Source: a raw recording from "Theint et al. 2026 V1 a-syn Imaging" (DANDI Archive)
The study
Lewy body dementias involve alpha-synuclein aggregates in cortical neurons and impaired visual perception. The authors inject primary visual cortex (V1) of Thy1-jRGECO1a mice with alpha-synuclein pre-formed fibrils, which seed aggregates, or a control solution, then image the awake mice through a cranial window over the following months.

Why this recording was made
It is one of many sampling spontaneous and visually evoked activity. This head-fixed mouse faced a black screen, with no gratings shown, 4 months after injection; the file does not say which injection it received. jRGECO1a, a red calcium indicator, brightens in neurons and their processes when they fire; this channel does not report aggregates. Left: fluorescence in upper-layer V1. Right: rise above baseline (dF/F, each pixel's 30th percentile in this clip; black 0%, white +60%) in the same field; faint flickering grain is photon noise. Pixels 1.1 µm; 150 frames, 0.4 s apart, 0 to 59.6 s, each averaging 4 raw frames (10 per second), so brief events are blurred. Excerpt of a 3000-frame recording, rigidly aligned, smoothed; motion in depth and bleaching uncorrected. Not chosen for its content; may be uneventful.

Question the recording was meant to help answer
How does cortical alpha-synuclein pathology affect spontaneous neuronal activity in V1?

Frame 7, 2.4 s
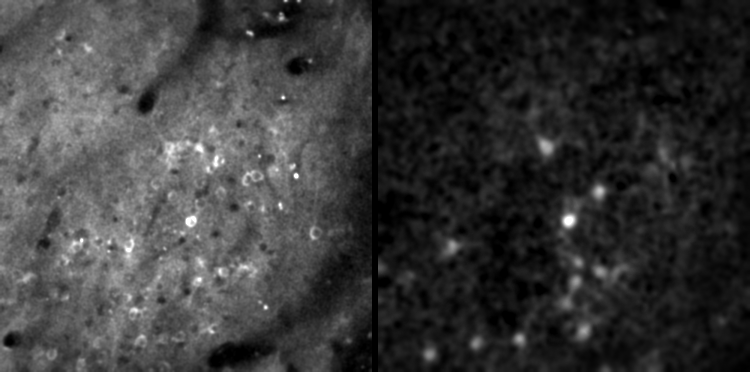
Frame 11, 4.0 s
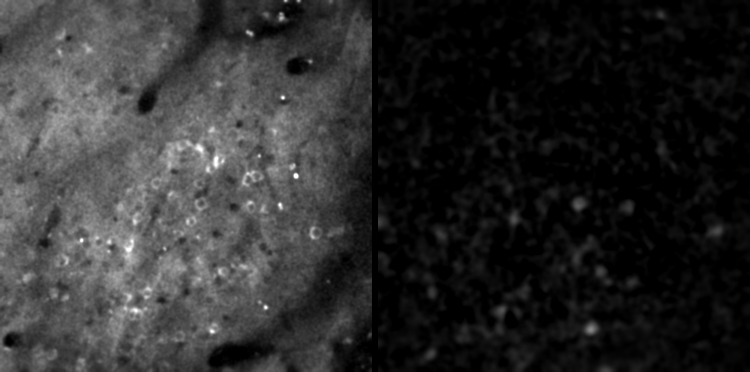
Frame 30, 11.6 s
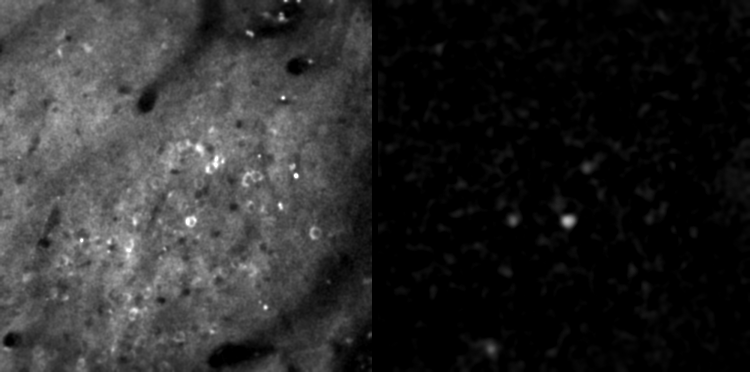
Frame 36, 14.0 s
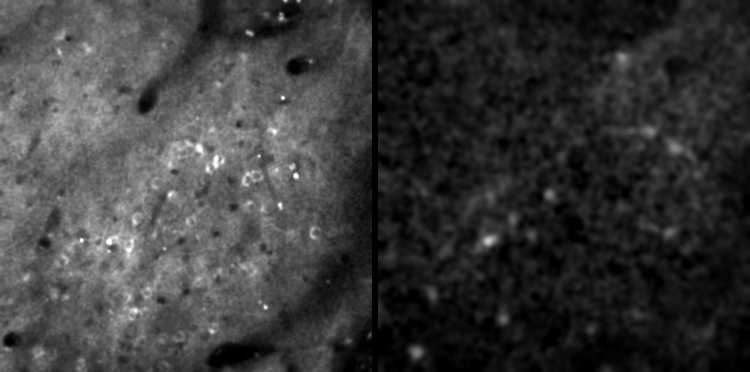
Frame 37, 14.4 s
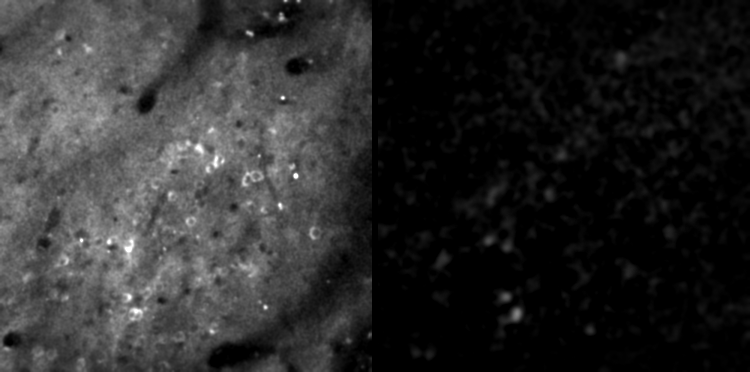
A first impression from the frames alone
A line of neighbouring neurons is recruited repeatedly in varying subsets. Seen: at 59.6 s the ring-shaped neuron and three somata below it are lit as a nearly straight chain. At 1.6 s the same central cell and at least two of the same lower positions are lit. One lower partner returns with it at 2.4, 16.4, 35.6, 49.2 and 54.4 s, often with little neuropil signal, and the earlier analysis gave a correlation of 0.67 between the two. At 44.0 to 45.2 s the central cell fires with its upper neighbour instead, so the chain is not one obligatory unit. Inference: a local subnetwork with shared input or recurrent coupling, which the central cell joins more often than the others. A single labelled process threading the row, or light spread between close cells, could exaggerate the link. The 0.4 s bins cannot show the direction of any spread.

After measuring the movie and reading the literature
Two nearby neurons co-fire; no row shown
In one minute of an awake mouse's visual cortex, a bright neuron fired together with a cell 46 micrometres away in 7 of its 12 active episodes, but all four cells of the proposed row were on together in only 1 of 150 time bins, and repeated co-firing of this kind is already well known.

The first reader saw a bright ring-shaped neuron and three cell bodies below it light up as a chain, and proposed a local subnetwork recruited in varying subsets.

What could not be tested comes first. The full recording at 10 frames per second, the animal's behaviour, the source paper's text and the injection are unavailable. The row cannot be sought elsewhere, because the same-mouse movies show other fields.

The row as a unit is not established. Its four cells are on together in 1 of 150 bins. The cell M has three episodes in the minute and is uncorrelated with B and D below it. Collinear four-cell activity comes from two events, and p against shuffled positions is 0.036, uncorrected. Of five other movies, one shows a comparable excess (p 0.016) and four do not. These weak excesses count for a row and I report them, but shuffling positions also destroys ordinary local clustering, so they do not single out a line.

The pair C–B, 46 µm apart, is real co-activity. B joins 7 of 12 C episodes (p 0.007) and C joins 8 of 11 B episodes. The correlation, 0.64 with a circular-shift maximum of 0.27, holds in both halves of the clip, after removal of shared population activity, and in low-neuropil bins (0.69). As one of 2,346 pairs it falls just short of the family-wise limit of 0.66. Light spread is unlikely: M lies nearer to C and correlates at 0.15, where adding one tenth of C's signal would have given 0.42. C is, however, slightly raised when B fires alone. Each cell also fires without the other, so they are two cells.

Most of the listed events are confirmed. At 49.2 s C is weak (3.5 SD), and neuropil rises at least 5% in 5 of 18 joint bins, so "little neuropil" holds often but not always.

Averaging four frames could merge cells that fire in sequence into one bin, and a short excerpt leaves few events; either could create the look of a chain. Neither explains why B joins while M between them stays silent.

The best account is an ordinary, strongly correlated pair, with two broader events making it look like a row. Shared input and recurrent coupling are both inference; direction is unreadable at 0.4 s. My claim covers one pair in one minute of one mouse.

The nearest paper I opened, PMC8376248, describes repeated spontaneous ensembles in awake V1 found by the same kind of pair test. Nothing established here goes beyond it, and nothing bears on synuclein pathology.

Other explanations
1. Light spread or neuropil. For: the cells are close; C averages 0.098 in 10 B-only bins against 0.025 in quiet bins, and in 18 C-only bins M is 0.046 against 0.029 and D 0.061 against 0.034. Against: B stays at 0.016 (quiet 0.019) in those C-only bins; M, nearer to C, has r 0.15, while adding 10% of C to M would give 0.42; C–B is 0.69 in low-neuropil bins. About 0.03 for C–B; minor mixing in M is possible because its r falls with larger ROIs.
2. One threading process or one cell seen twice. Against: 5 of 12 C episodes lack B, 3 of 11 B episodes lack C; the correlation map of C has no bridge through M. About 0.03.
3. Arousal or motion. For: two events are broad and behaviour is not recorded in the clip. Against for the pair: r 0.61–0.72 after removing the mean, five components or T's bins. About 0.1 for the pair; about 0.6 for the three- and four-cell frames.
4. A true ordered row. For: the uncorrected p values 0.016 to 0.04 above. Against: 1 of 150 bins, two events, M–B and M–D slightly negative, 4 of 5 other movies without excess. About 0.05.
5. Chance among 2,346 pairs. For: the all-pairs shift-null maximum is 0.66 at the 95th percentile, above C–B's 0.64, so it does not pass family-wise. Against: 10 pairs reach 0.64 against 0.13 expected; both halves agree. About 0.05.
6. Processing. The 4-frame average (0.4 s) merges cells that fire in sequence and hides order, and a 60 s excerpt of 300 s leaves few events. It could have produced same-bin four-cell frames; it would not produce the pair's specificity (B in, M out). Smoothing is a few px against 46 µm. Does not explain the pair.
7. Pathology: injection unknown, cannot be tested.

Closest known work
Nearest: PMC8376248 (opened, passages): co-active ensembles of layer 2/3 V1 neurons in awake mice, spontaneous and evoked, built from circular-shift tests on pairs. Same: spontaneous co-activity, same kind of test. Differs: longer recordings tracked over weeks, GCaMP6. Left as new: nothing established; only an unproven in-plane row.
PMC4338011 (opened, passages): awake mouse V1, mean spontaneous pairwise correlation 0.023, weakly declining with distance (r -0.061). Same: low average correlation (bin means 0.009–0.024 here). Differs: group statistics.
PMC8643497 (opened, passages): fibril-seeded mice, layer 2/3 S1, correlations unchanged at rest and raised with whisking. Differs: striatal seeding, S1; injection unknown here.
PMC5078743 (opened, passages): mouse V1 minicolumns with weak tuning clusters. Differs: those run perpendicular to the surface; this row lies in the image plane.
PMC6658836 (opened, passages): adjacent pairs have varied, pair-specific correlation patterns (anaesthetised rat S1). Differs: electrical recording, species, state.

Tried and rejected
Light spread (injected-bleed control), global events as the cause of C–B, firing order from lags (C–B peaks at zero lag, 0.55 and 0.46 on either side, unresolvable), a distance law in this field (none), the row as a unit (second of 32 collinear quadruples, mean r 0.209, carried by C–B; non-collinear 99th percentile 0.219), the same field in the same-mouse movies (not found). Also dropped: my own idea that C is a hub joining T and B, since C–T vanishes outside T's active bins. Checks. One search was refused at the limit.

